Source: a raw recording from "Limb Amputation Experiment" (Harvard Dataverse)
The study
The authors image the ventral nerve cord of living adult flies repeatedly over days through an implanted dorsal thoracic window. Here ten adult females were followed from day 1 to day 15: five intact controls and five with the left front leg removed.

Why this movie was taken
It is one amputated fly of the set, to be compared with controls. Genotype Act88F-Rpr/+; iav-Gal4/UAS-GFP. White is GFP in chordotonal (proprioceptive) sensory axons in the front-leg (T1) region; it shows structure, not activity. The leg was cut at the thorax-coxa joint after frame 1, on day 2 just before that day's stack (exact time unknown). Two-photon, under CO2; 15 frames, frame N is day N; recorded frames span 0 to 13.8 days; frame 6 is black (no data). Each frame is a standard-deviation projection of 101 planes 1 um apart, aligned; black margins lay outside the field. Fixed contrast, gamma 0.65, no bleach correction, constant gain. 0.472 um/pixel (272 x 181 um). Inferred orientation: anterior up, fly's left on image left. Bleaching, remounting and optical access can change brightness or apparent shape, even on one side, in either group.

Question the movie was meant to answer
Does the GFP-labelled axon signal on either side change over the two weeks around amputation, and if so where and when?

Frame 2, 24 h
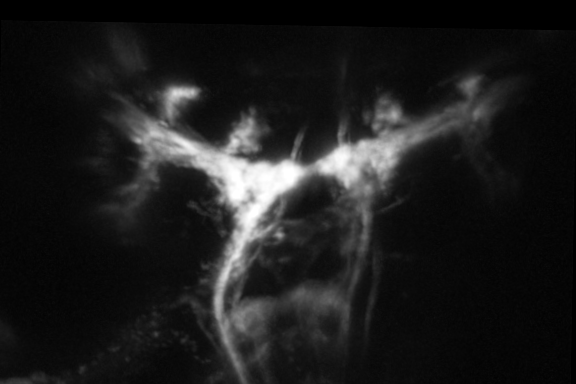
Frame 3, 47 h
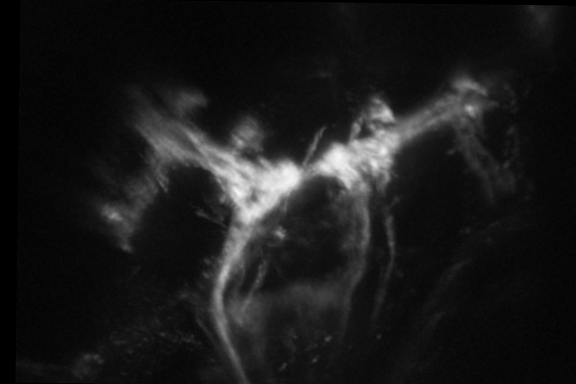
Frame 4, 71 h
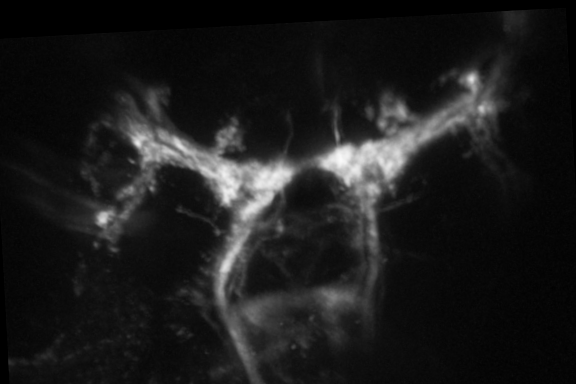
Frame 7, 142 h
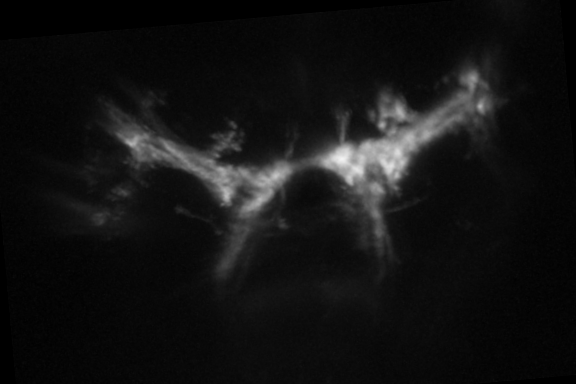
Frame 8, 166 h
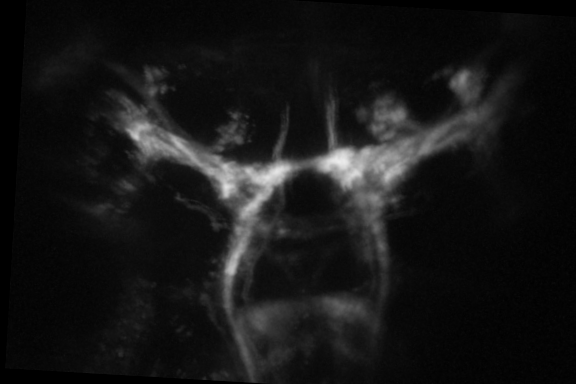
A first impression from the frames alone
Labelled central axon tract persists almost 13 days after the leg was removed. Seen: the left tract reaches the midline unbroken in every recorded frame, and terminal field and posterior bundle are still present at 331 h. Known: many severed fly axons fragment within about a day or two and glia clear the debris within days; severed gustatory axons leave this neuromere within 48 h (cited in the notes). Inference: leg chordotonal axons degenerate unusually slowly, or packed GFP debris is not cleared, or axons from organs not in the removed leg share the path. A single broad driver and GFP alone cannot separate these.

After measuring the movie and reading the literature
Part of the nerve pathway survives leg removal
After a fly's front leg was cut off, some labelled nerve endings on that side almost vanished within about a week, but a dimmer pathway could be seen for two weeks in all four cut flies examined; it may consist of nerve fibres from other body parts that were never cut, which these images cannot prove.

Untested first: nothing here separates cut from uncut axons, and continuity in depth cannot be checked in projections. What follows about cause is inference.

The observation is real. In 4 of 4 amputated flies measured, a left tract still joins the midline terminal at the last usable frame, at 8 or more times background. In LR_fly2 the left terminal and posterior bundle end at 0.44 and 0.46 of their starting brightness, against 0.88 and 0.96 on the uncut side.

The first reader left out that persistence is selective. On the cut side the antero-medial tuft falls to 0.06-0.17 of its starting left/right ratio in 4 of 4 amputees (0.61 in both controls), and the hooked lateral arbor to 0.03-0.10 of its own brightness (controls 0.94 and 0.39). The lateral tract and medial terminal settle at 0.38-0.72, the posterior bundle at 0.47-1.14.

Part lost and part kept is what a mixture of cut and uncut axons would give. iav-Gal4 is broad: it labels the wing radius organ, whose axons enter the cord, and ascending club axons have been traced from front and middle legs. Severed wild-type antennal chordotonal axons degenerate completely when scored at 7 and 14 days. One thin twig in LR_fly2 keeps its course to frame 15. I put this reading at about 0.55.

Several results go against it or fail to help. The tract becomes grainier after amputation in 4 of 4 flies, as debris could. The ratios level off, but so does the tuft in 3 of 4, so a plateau is not proof of life. The posterior bundle, expected to hold ascending fibres, is clearly best preserved in only 2 of 4 and halves in the others. The twig is one case, uncertain before frame 4 and beaded at the end. In LR_fly2 the left lateral tract keeps as much of its own brightness as in controls, so its loss shows only against the right side. No paper opened places uncut fibres in the lateral tract, near the leg-nerve entry.

The projection could make fibres at different depths look like one unbroken tract; it is unlikely to produce one-sided loss of tuft and hook in four flies.

The source paper plots left-side loss in two regions, calls it uneven, and proposes populations of differing robustness or T2/T3 terminals spared by the cut. Its figures were not available. What remains new is a ranking of compartments. Labelling femoral axons alone is the decisive test, which these movies cannot supply.

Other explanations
1. Uncleared GFP debris, as main cause about 0.2; as a minor part likely. For: left/right texture index rises from frame 1 in 4 of 4 amputees (LR2 0.69 to mostly 1.1-1.4; LR3 0.80 to 1.0-1.6; LR4 0.93 to 1.0-1.5; LR5 1.28 to 1.3-2.1), against 0.87 to 0.62-1.0 and 1.30 to 0.93-1.45 in controls; the hook becomes scattered puncta; a static residue would also plateau. Against: front-leg injury raises glial Draper in the cord within 24 h; the twig in one fly. Fewer fibres or dimness could also raise the texture index.
2. Severed chordotonal axons persist structurally about 13 days, about 0.1. For: not excluded; the source paper mentions populations of varying robustness. Against: antennal chordotonal axons degenerate completely at the times scored, and tuft and hook are lost; but JO neurons are only a related class.
3. Incomplete cut, or a chordotonal organ proximal to the cut, about 0.1 (a form of uncut axons). For: would explain the lateral tract. Against: an incomplete cut is unlikely in 4 of 4 flies; a proximal organ is untested.
4. Projection artefact, about 0.05. The projection flattens 101 um, so fibres at other depths (e.g. wing neuropil) could overlie the tract and make it look unbroken. It cannot easily make tuft and hook disappear only on the cut side in 4 of 4 flies.

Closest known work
Nearest, PMC9411199 (opened in part): same flies; left T1 loss, uneven across regions, T2/T3 or robustness explanation. Left as new here: a per-compartment ranking and the day-15 residue in 4 flies; no new mechanism.
PMC5565368 (opened in part): front-leg injury in the adult cord, Draper up at 24 h; Gr22c gustatory axons at 2 days preserved by Wlds and uncleared in draper mutants. Differs: other neurons, fixed tissue, shorter.
PMC11724096 (opened in part): wild-type Johnston's organ projections degenerate completely; dNmnat preserves them to 14 days. Differs: brain, about 40 neurons.
PMC12975126 (opened in part): wing radius chordotonal organ is iav-Gal4 positive, tegula organ is not. Anatomy only.
PMC12048489 (opened in part): front- and middle-leg FeCO axons, ascending club axons. Anatomy only.
PMC8665017 (opened in part): iav-Gal4 as FeCO axon label in T1. No injury.
PMC10442544 (not opened): review of fly axon degeneration.

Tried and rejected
Left/right hook ratio: unstable because the right hook is dim (control C3 swings 0.06-2.6, C4 0.5-3.9). Plateau as proof of living axons: rejected, since the tuft levels off too in 3 of 4 amputees. Posterior bundle as best preserved: holds clearly in 2 of 4 only. Fine-texture correlation: frame 1 against 12-15 on the left is 0.24, 0.15, 0.13, 0.10 in amputees and 0.50, 0.35 in controls, but the uncut right side is as low in LR3 (0.16), LR5 (0.05) and C3 (0.14), so not used. Searches for a chordotonal organ proximal to the cut and for intersegmental FeCO axons gave no decisive paper.

